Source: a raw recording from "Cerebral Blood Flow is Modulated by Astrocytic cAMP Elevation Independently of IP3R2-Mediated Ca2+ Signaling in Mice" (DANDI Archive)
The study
The authors ask whether a rise in cAMP in mouse cortical astrocytes, which wrap the brain's blood vessels, changes vessel diameter, and whether this needs calcium release through IP3R2. Other recordings use a light-activated cyclase (bPAC), IP3R2 knockouts or startle.

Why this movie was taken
It is one of several whisker-stimulation recordings (30 s, 1 min or 2 min) serving as comparisons. A male C57BL/6j mouse, 20 weeks, received 2 min of stimulation; its start is not stored, and awake or anaesthetised is not stated. Somatosensory cortex is viewed from above with a one-photon macroscope (560 nm excitation). Left: fluorescence of Pink Flamindo in astrocytes, brighter as cAMP rises; vessels are dark, single cells unresolved. Right: smoothed change from the first 40 s, mid-grey none, black -2%, white +2%, with each pixel's slow trend removed, so slow changes may be reduced or distorted. Blood volume, movement and bleaching also alter brightness; motion is uncorrected. The 160 frames run from 0 to 636 s, 4 s apart, each averaging 10 raw frames (5 per s). Scale not recorded; orientation may be rotated or mirrored. Not chosen for its content; may be uneventful.

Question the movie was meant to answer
Does the astrocytic cAMP signal over somatosensory cortex change during or after whisker stimulation, and if so, when, where and in which direction?

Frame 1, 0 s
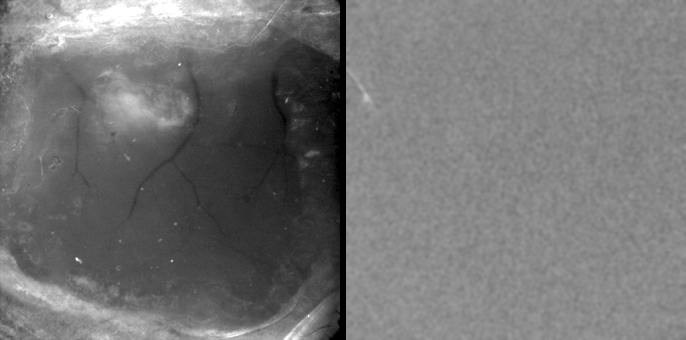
Cortical astrocytes here form a continuous sheet whose endfeet wrap the vessels, and Pink Flamindo reports the cAMP summed over many of these unresolved cells. In other work, astrocytic cAMP rises when noradrenaline or adenosine acts on Gs-coupled receptors, or when potassium released by active neurons drives bicarbonate-sensitive adenylyl cyclase; phosphodiesterases then break it down. Whisker deflection excites barrel cortex through the thalamus, and local arterioles normally dilate within seconds. The experiment asks whether two minutes of this input also shifts astrocytic cAMP, locally over the barrels or across the whole cortex, as an arousal signal might. Extra blood absorbs light near 560 nm, so dilation alone could dim the sensor and mimic a fall in cAMP.

The tissue now appears to be at rest. Branching surface vessels stand out dark, because haemoglobin absorbs light and these vessels lie above the labelled cells, while the parenchyma between them glows dimly and fairly evenly. The much brighter patch beside the central vessel is probably dense sensor expression or altered tissue, not necessarily high cAMP. The change map is almost uniform, with no focus over the cortex or along vessels, as expected for a frame inside its own reference period.

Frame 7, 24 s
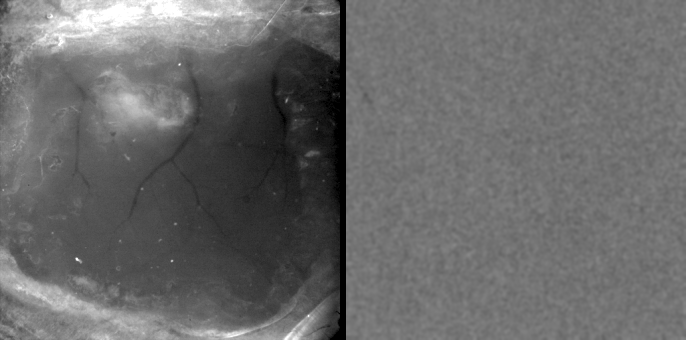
The astrocytes show no localised cAMP response over these 24 s, and the cortex still appears to be at rest. Pink Flamindo fluorescence drifts down by only a few tenths of a percent, from slightly above its reference level to slightly below. The drift is nearly equal over parenchyma, vessels and the non-cortical rim of the window. A fall in astrocytic cAMP should be confined to sensor-expressing cortex, and dilation should dim tissue most around active barrels and along arterioles. Sharing the change with the rim instead points to lamp drift or bleaching not fully removed by detrending, although a small cortex-wide change hidden within it cannot be excluded.

The surface vessels keep the same course and apparent width, so no dilation is resolved at this magnification. Because this interval lies within the 40 s reference, it mainly sets the baseline: a convincing later response must exceed this drift and follow cortical anatomy.

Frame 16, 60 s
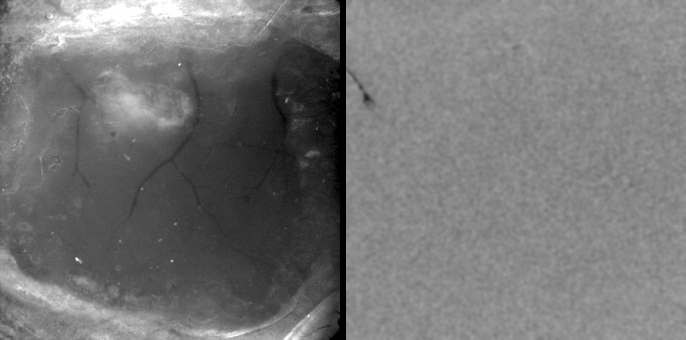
The cortical astrocytes still show no resolved cAMP response. The only localised change lies at the lateral margin of the window, outside the clear cortex. There a thin line ending in a small wedge was faintly bright at 0 s, had turned slightly dark by 24 s and darkens progressively to about 56 s, without visibly spreading into the parenchyma.

A fall in astrocytic cAMP should cover a patch of labelled tissue or follow endfeet along vessels, not form one sharp streak at the rim. Blood or fluid collecting in a small marginal vessel or crevice is a plausible guess, since haemoglobin absorbs near 560 nm; slight movement of the rim is another possibility.

The whole field brightens by about 0.3% within 4 s at 60 s, the largest step so far. The rims gain at least as much as the cortex, so a change in illumination is likelier than astrocytes making cAMP. No surface vessel visibly dilates or departs from its reference brightness, and the tissue beyond the central vessel's fork is unchanged, so neither blood nor astrocytes yet mark the start of stimulation.

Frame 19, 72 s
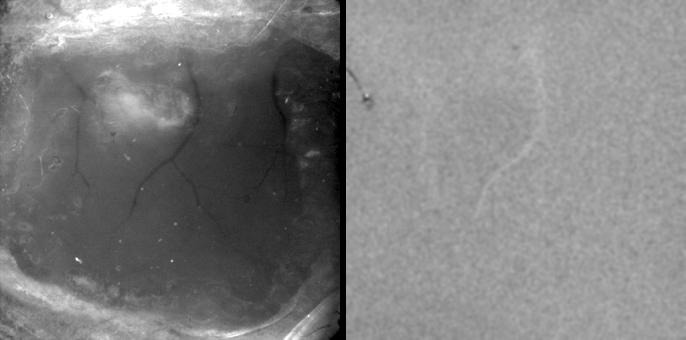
The surface vessels now give the first cortical change that follows anatomy, and it is probably vascular rather than astrocytic. By 72 s the central vessel's trunk and one daughter branch are about 0.15-0.2% brighter than the tissue beside them, the other branch less clearly so, and the vessel on the far side of the bright patch brightens too. The signal lies on the vessels themselves, so less light absorption by their blood is the simplest explanation. If these are veins, fresher blood draining active cortex could do this, since deoxyhaemoglobin absorbs more than oxyhaemoglobin near 560 nm; extra blood alone would darken them. The central trunk keeps its width and the cortex does not jump sideways, so neither calibre change nor movement is resolved. A cAMP rise confined to endfeet cannot be excluded, but the neighbouring parenchyma does not brighten with it.

The stimulus has probably just begun: in other whisker recordings of this series, made in other mice and in this one, vessels brighten in the same way from about 64-72 s. Its onset is not stored, so this is an inference.

Brightening over the whole field from 68 s includes the rims, favouring illumination. The marginal wedge gains a bright core, so a shifting surface there now seems likelier than pooling blood.

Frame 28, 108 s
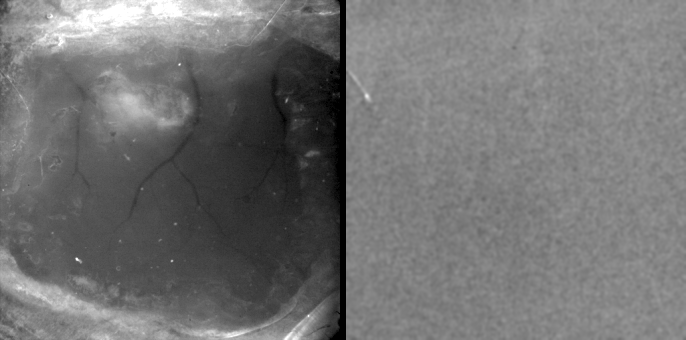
The cortex beyond the central vessel's fork now dims as a bounded patch, the first change that lies in labelled parenchyma. It emerges by about 76 s and deepens to roughly 0.1% below the surrounding cortex by 96-108 s, fading outward over about a quarter of the window's width. Its size and place would suit an active barrel region. Local hyperaemia is the likeliest cause: dilated arterioles and filled capillaries bring in haemoglobin, which absorbs the excitation and part of the emission. A real fall in astrocytic cAMP would look the same, and this sensor also responds to pH (PMC5544736), so one wavelength cannot separate them. Nothing suggests rising cAMP.

The surface vessels stay brighter than their flanks from 72 to 96 s, along the central vessel and the vessel on the far side of the bright patch, then fade by 100-108 s. An early surge of oxygenated venous blood is a plausible guess. No diameter change is resolved.

The whole field stays about 0.4% above reference until 100 s and falls to near reference by 108 s. The rims share this, so it is probably illumination, but the local dimming persists through it. The marginal streak has reversed from dark to bright, favouring a shifting surface there over pooling blood.

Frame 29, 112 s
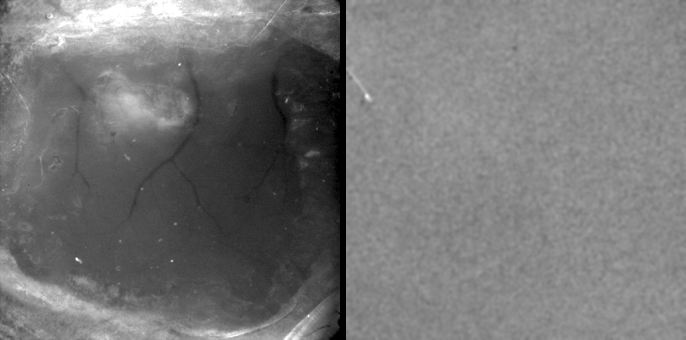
The patch of cortex beyond the central vessel's fork keeps its local dimming, about 0.1% below its surroundings at both 108 and 112 s. The whole field brightens by about 0.1% in these 4 s, which could pass for recovery, but the tissue's contrast with its neighbours does not change. Local hyperaemia sustained by continuing whisker input would behave this way, as extra haemoglobin keeps absorbing light; a small maintained fall in astrocytic cAMP remains possible. No cortical patch brightens clearly above the field, so nothing suggests a cAMP rise.

The surface vessels have lost the brightening of 72-96 s, although the parenchymal dimming continues. Large vessels and the tissue bed thus follow different time courses. One guess is that venous oxygenation overshoots early and settles while tissue blood volume stays raised. No calibre change is resolved.

The bright patch beside the central vessel gains slightly more than the field. It does so when the whole field steps up elsewhere in this recording, so a brighter lamp there is a simpler explanation than its astrocytes raising cAMP. The marginal streak stays bright, still confined to the rim.

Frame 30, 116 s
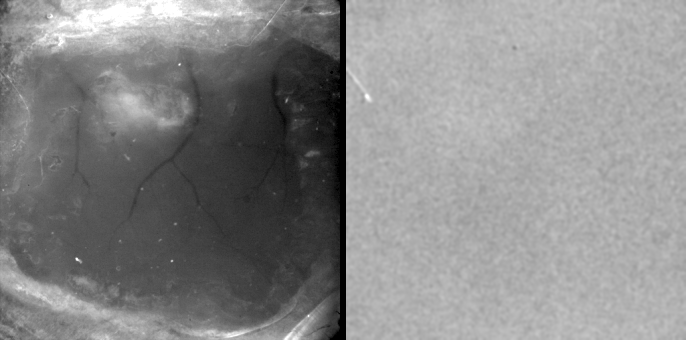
The dimmer patch of cortex beyond the central vessel's fork survives a step of nearly 0.6% in the whole field within 4 s, still about 0.1% below its surroundings. Parenchyma, surface vessels and both non-cortical rims share the step, so a shift in illumination is its likeliest cause. Rising cAMP should favour sensor-expressing cortex, and the central cortex gains no more than the rims. Because the local dimming is measured against neighbouring cortex, it does not depend on the lamp. It therefore remains the best candidate for a response, most simply more absorbing blood in active cortex, with a maintained fall in astrocytic cAMP as the alternative.

The bright patch rises a little more than the field, mostly in proportion to the step. Its astrocytes may add a little cAMP signal, but that cannot be separated from illumination.

No surface vessel visibly changes calibre or stands out in the change map. Functional hyperaemia is thus suggested by the tissue rather than shown by a widening vessel, and at this magnification a few percent of arteriolar dilation would be missed.

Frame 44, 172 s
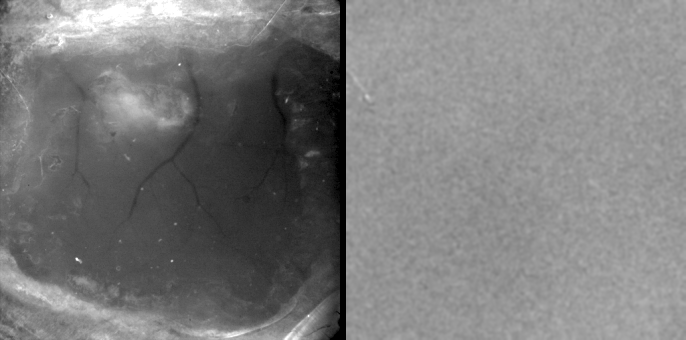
The patch of cortex beyond the central vessel's fork stays about 0.09% dimmer than its surroundings throughout 116-172 s, a plateau rather than a drift. The effect is tiny but well above this patch's scatter before 60 s. In this mouse's 1-min recording a similar patch dims for only about a minute, starting at a similar time. Here it has already lasted over 90 s, so it probably follows the duration of whisker input. Sustained hyperaemia fits: in awake mice, arterioles stay dilated as whisker stimulation is prolonged, and astrocytic calcium amplifies the late part (PMC9780254). More haemoglobin would hold the tissue dim. A maintained fall in astrocytic cAMP cannot be excluded, and a local rise is not seen here.

The whole field holds its raised level to about 144 s, eases by 152-168 s and drops further by 172 s, to about 0.4% above reference. The rims rise and fall with cortex, so illumination remains likelier than astrocytes raising and then clearing cAMP everywhere.

The central vessel is at most slightly darker than its flanks and none visibly dilates. The vessels' early brightening therefore did not last as long as the tissue dimming.

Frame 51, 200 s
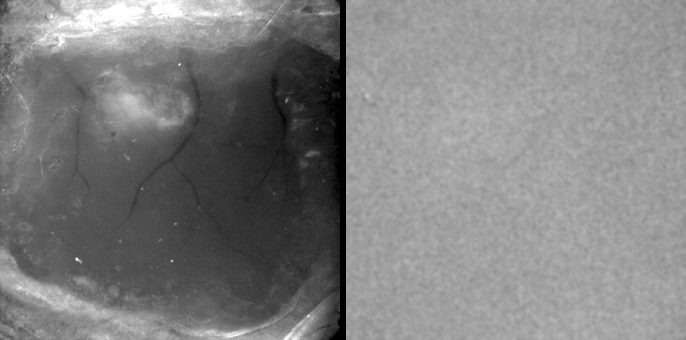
The cortex and its surface vessels now appear to leave the stimulated state. The local dimming beyond the central vessel's fork, steady since about 76 s, begins to lift at 192 s and has at least half gone by 196-200 s. In the 1-min recordings of this series it lifts about a minute earlier, so whisker input here probably ran from roughly 60 to 180 s. Extra blood draining from the tissue would restore its brightness within seconds.

The surface vessels darken as the tissue recovers. The central trunk falls from 184 s to nearly 0.2% below its flanks at 196 s, with both daughter branches, a finer twig and a fainter segment on the vessel at the opposite side of the clear cortex from the bright patch; most has gone by 200 s. If these are veins, oxygenation dropping below baseline would do this. In other work, whisker responses are followed by an undershoot of blood volume (PMC12604857), but less blood alone would brighten them. The central trunk's width and position do not change, so neither calibre change nor movement explains it visibly.

A cAMP change restricted to endfeet is less likely, because the signal lies on the vessels. The field brightens by 0.2% at 200 s, rims included, which does not establish rising astrocytic cAMP.

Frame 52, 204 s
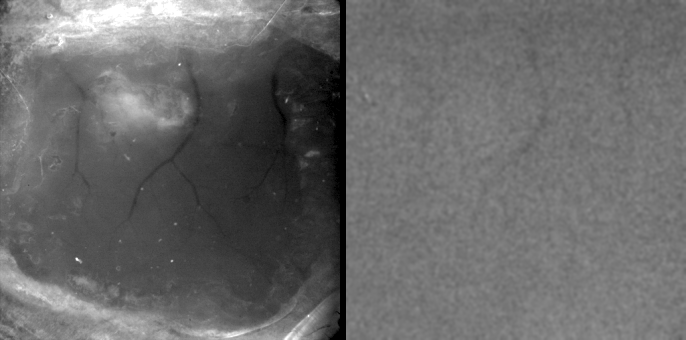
The cortex beyond the central vessel's fork has returned to the brightness of its surroundings, so the local dimming seen since about 76 s is over. Hyperaemia subsiding after the whisker input fits; if astrocytic cAMP had fallen instead, it recovered within about 12 s across the whole patch, which would be quick for a signal in other work rising over tens of seconds of noradrenergic drive (PMC6981284).

The surface vessels darken again at 204 s, about 0.1% below their flanks along the central trunk to its fork and one daughter branch, with traces on the vessels to either side. Fainter than at 196 s, this continues a disturbed period of some 20 s, probably of venous oxygenation or blood content. No calibre change is resolved.

The whole field dims by almost 0.7% within 4 s. Both rims lose about as much as the cortex or more, which favours illumination, while the extra loss at the upper margin may belong with the vessels, since both brightened together after 72 s. The bright patch's slight excess shrinks with the field, as expected if it mostly followed the lamp. The astrocytes show no separate cAMP change.

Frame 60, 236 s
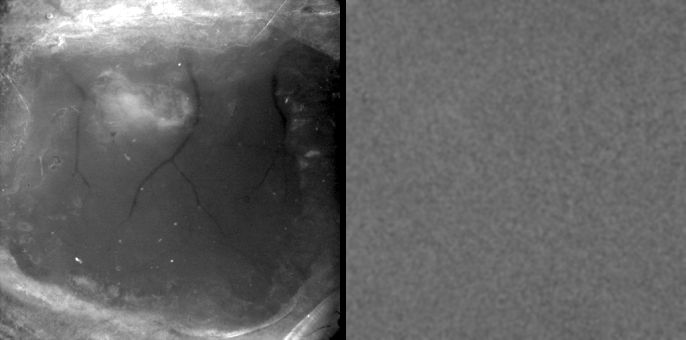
The surface vessels settle back to their reference state. After 204 s the central trunk and its branches stay at most faintly dark until about 212-216 s and are indistinguishable from their flanks by 228-236 s. A disturbance of blood oxygenation or content confined to the half-minute after the probable end of stimulation fits better than spontaneous vasomotion, which would keep recurring. Vessel calibre does not visibly change.

The patch of cortex beyond the central vessel's fork remains level with its surroundings, within a few hundredths of a percent, so the dimming of the stimulation period does not return. The astrocytes show no delayed local cAMP rise or fall after it. A small slow change could still be hidden, but not one as large and as bounded as that dimming.

The whole field falls by about 0.2% between 208 and 216 s and then stays low, roughly 0.3% below reference. Upper rim and central cortex fall by nearly the same amount, so drifting illumination, perhaps reshaped by detrending, remains likeliest.

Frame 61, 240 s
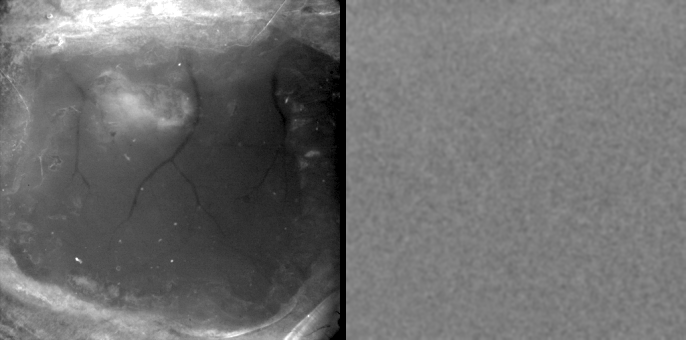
The cortical astrocytes show no cAMP response of their own here. The whole field brightens by about 0.3% within 4 s, returning from slightly below reference to about its reference level. The non-cortical upper rim gains more than the central cortex, which a rise in cAMP within sensor-expressing astrocytes would not produce. A shift in illumination therefore remains the likeliest cause.

The abrupt reversal also argues that the low period through 236 s was not a cortex-wide cAMP fall or gain in blood, since broad astrocytic cAMP recovery would probably take several frames, and blood leaving the tissue should affect cortex more than rim. The surface vessels neither stand out in the change map nor visibly change calibre. The cortex beyond the central vessel's fork stays level with its surroundings, as expected some 40 s or more after its local dimming lifted. A small signal beneath this shared step cannot be excluded.

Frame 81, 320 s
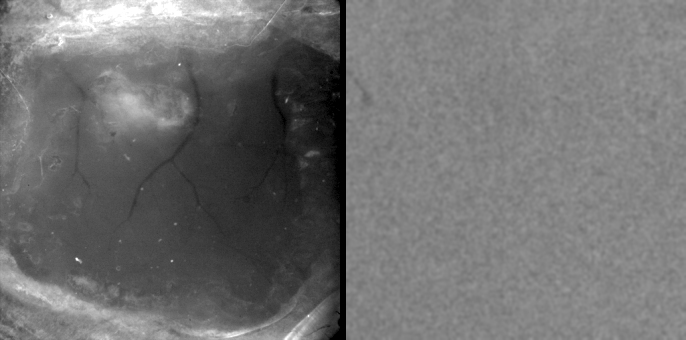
The surface vessels fluctuate only weakly, and the cortex beyond the central vessel's fork stays level with its surroundings, so neither blood nor astrocytes show a delayed local response. At 252 s the central trunk and the vessels to either side are faintly darker than their flanks for a single frame. By 268 s this has gone, and from about 284 s the central trunk is at most slightly bright, near the noise, through 320 s. Small swings in blood content or oxygenation could do this in either direction. No calibre change is resolved. These changes are smaller than the brightening at 72-96 s and the darkening at 196 s, and nothing else in the tissue accompanies them, so they probably reflect resting variation rather than a second response.

Cortex and non-cortical rim dip together by about 0.1% at 252 s, sit slightly higher from 264 to about 312 s, then ease down by 320 s, so drifting illumination remains likelier than astrocytic cAMP rising and falling. The marginal streak darkens gradually by 308-320 s, supporting a shifting surface there. Detrending could hide a slow cAMP change over the whole cortex.

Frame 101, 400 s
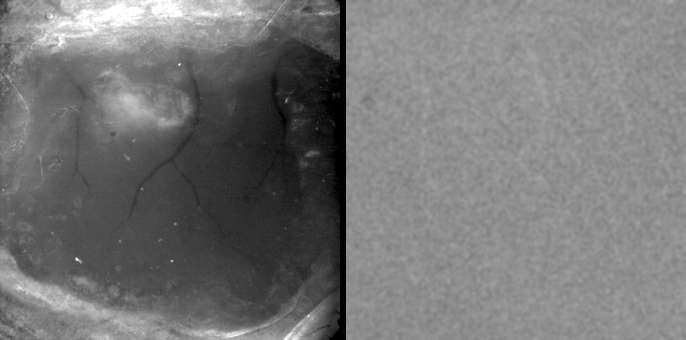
The cortical astrocytes still show no cAMP response of their own. The whole field dims between 320 and 348 s to slightly below reference, recovers by 360 s and, after a small dip at 384-392 s, ends slightly above reference at 400 s. The full swing is about half a percent. Cortex and non-cortical rim move together, so drifting illumination remains likelier than astrocytes lowering and then raising cAMP. The bright patch swings slightly more than the rest, as it does whenever the field steps, so this needs no extra cAMP or blood. The cortex beyond the central vessel's fork stays level with its surroundings.

The central vessel's trunk brightens faintly at 372 s, is not distinct at 388 s, and brightens again at 400 s. This continues the weak, irregular vascular fluctuation, probably in blood content or oxygenation. No calibre change is resolved, and the tissue shows no late reaction some 200 s after the local dimming lifted. The dark marginal streak shrinks to a faint spot, still confined to the rim.

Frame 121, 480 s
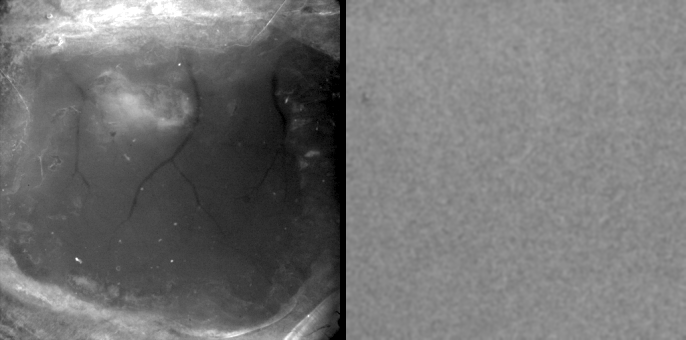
The cortical astrocytes again show no cAMP response of their own. The whole field eases below its 400 s level at 412 s, recovers by 428 s, drops by about 0.2% at 440 s while staying slightly above reference, and changes little to 480 s. The non-cortical rim follows the same course and the swings are only a few tenths of a percent, so unstable illumination remains likelier than astrocytes repeatedly making and clearing cAMP. No barrel-sized patch or perivascular band emerges.

The central vessel's trunk may brighten faintly at 428 s and, just above its fork, at 480 s, but it is indistinct between. This fits the earlier irregular fluctuation in blood content or oxygenation, and no calibre change is resolved. The local dimming of 76-196 s has no late counterpart, so whatever produced it, blood or cAMP, left no lasting local trace; a slow cAMP change could still be hidden by detrending. The marginal spot stays dark and confined to the rim.

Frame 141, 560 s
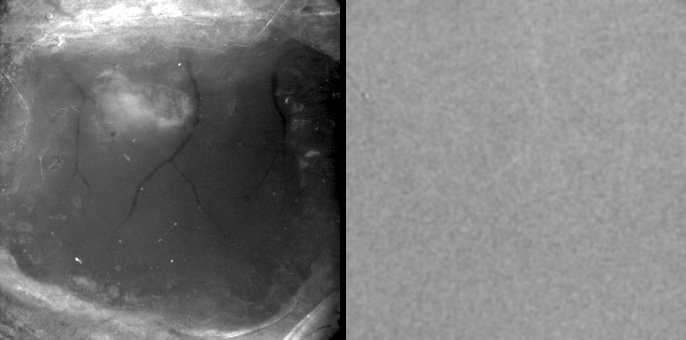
The cortical astrocytes show no distinct cAMP response within a slow brightening of the whole field. The field dips to near reference at 492 s, rises by 508 s, sags at 512-520 s, then climbs to roughly half a percent above reference at 548 s and stays raised at 560 s. Both non-cortical rims follow, so illumination probably drives it. The bright patch swings slightly more than the margins, but it also gains more than the field at earlier steps, so this is weak evidence for its astrocytes raising cAMP.

The cortex beyond the central vessel's fork becomes a few hundredths of a percent dimmer than its surroundings over this stretch. The change is gradual and other recordings of the series drift the same way late on, so it probably comes from detrending rather than from returning blood or falling cAMP.

The central vessel's trunk is faintly bright again at 560 s, continuing the irregular fluctuation in blood content or oxygenation, without visible calibre change. The marginal spot turns partly bright by 548 s, again suggesting a shifting surface there.

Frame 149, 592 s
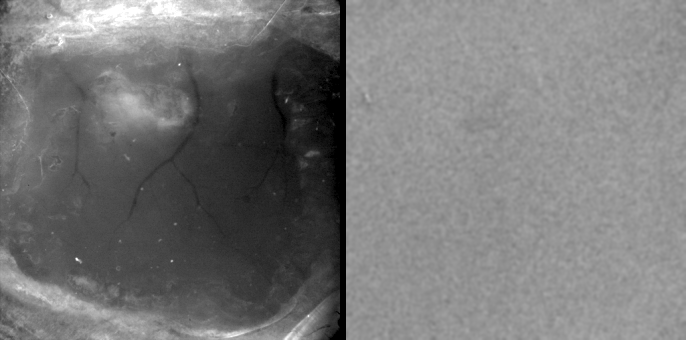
The cortical astrocytes show no cAMP response of their own as the brightening of 548-560 s is partly lost. The whole field falls by about 0.2% within 4 s at 564 s, recovers part of this by 568-572 s, and wavers until 592 s. The non-cortical rim takes part, so unstable illumination remains likeliest. The abrupt loss also argues against astrocytic cAMP behind that brightening, because clearance by phosphodiesterases across many cells would probably take several frames.

At 588-592 s a small, faintly dimmer spot appears over the lower part of the bright patch, about 0.1% below its neighbours. Local blood absorption, slight movement of this strongly fluorescent tissue or a small fall in cAMP could cause it, but two frames near the noise cannot establish a response. The vessel far from the bright patch may darken faintly at 564 s while the central trunk is at most weakly bright at 568-572 s, continuing the irregular fluctuation in blood content or oxygenation. Neither visibly changes calibre, and nothing resembles the bounded dimming of 76-196 s in its abruptness.

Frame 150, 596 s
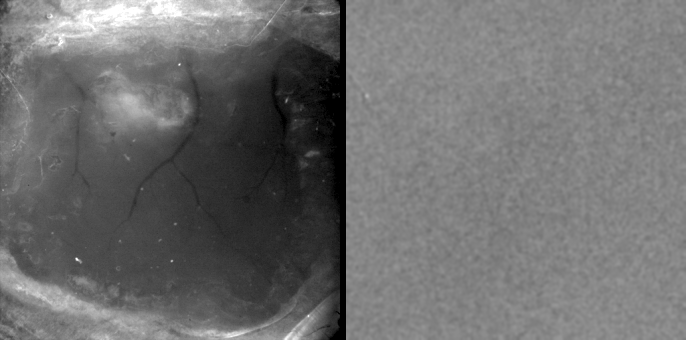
The cortical astrocytes show no cAMP response of their own. The whole field dims by about a quarter of a percent within 4 s, to near its reference level. The non-cortical upper rim dims as much as central cortex, and a cAMP fall in sensor-expressing astrocytes would not produce that, so unstable illumination remains likeliest. Tissue toward the vessel far from the bright patch may lose slightly more. A little more absorbing blood or a small cAMP fall could add this, but the difference is within earlier flicker and has no border.

The dimmer spot over the lower bright patch at 592 s is no longer distinct. A fall in cAMP there would probably have lasted longer, so noise, slight movement or a brief change in blood absorption now fits better. No surface vessel stands out in the change map or visibly changes calibre, and nothing identifies a late response to the whisker stimulus.

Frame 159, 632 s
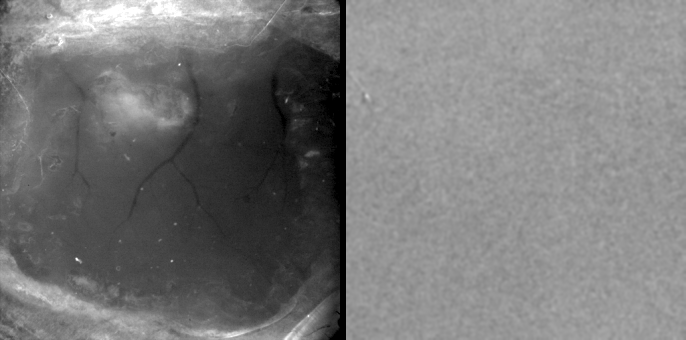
The cortical astrocytes show no resolved late cAMP response of their own. The whole field stays near reference until 616 s, brightens by 620 s, eases slightly to 628 s and reaches about 0.4% above reference at 632 s. The non-cortical upper rim gains at least as much as central cortex, so drifting illumination remains likelier than rising cAMP, and detrending is least reliable near the end of a trace. The lower bright patch may be faintly brighter than its surroundings at 616 and 624 s. Movement, less absorbing blood or a little more cAMP could explain this.

The central trunk may darken faintly at 624-628 s, close to the noise, and no vessel visibly changes calibre; the marginal streak brightens again, still confined to the rim. Across the recording, only the period from about 72 to 204 s stands out: vessels brighten, cortex beyond the fork dims for about two minutes, and vessels darken as it recovers. That sequence is probably the haemodynamic response to whisker input. It does not show that astrocytic cAMP stayed constant: blood absorption could mask a small local change, and drift or detrending a slow or cortex-wide one.

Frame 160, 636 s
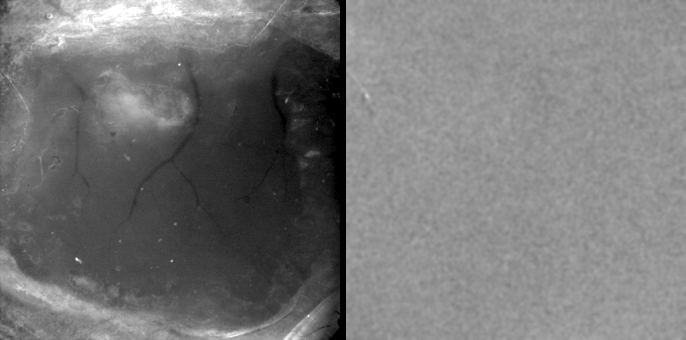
The cortical astrocytes show no cAMP response of their own in this last step. A small part of the field-wide brightening at 632 s is lost within 4 s. The non-cortical upper rim dims more than central and lower cortex, the reverse of what a cAMP fall in sensor-expressing astrocytes should produce. This supports unstable illumination over a cAMP rise at 632 s, although edge effects of detrending could also contribute.

The central vessel's trunk, beside the bright patch, may be faintly darker than its surroundings. Slightly more blood, or more deoxygenated blood, could absorb more light there, as could a small focus shift, but the trace is close to the noise and no calibre change is resolved. The marginal streak stays bright and confined to the rim. The recording thus ends at rest. My overall reading is unchanged: a local, probably haemodynamic response to the whisker input ran from about 72 to 204 s, and no astrocytic cAMP change can be separated from it or excluded beneath it.

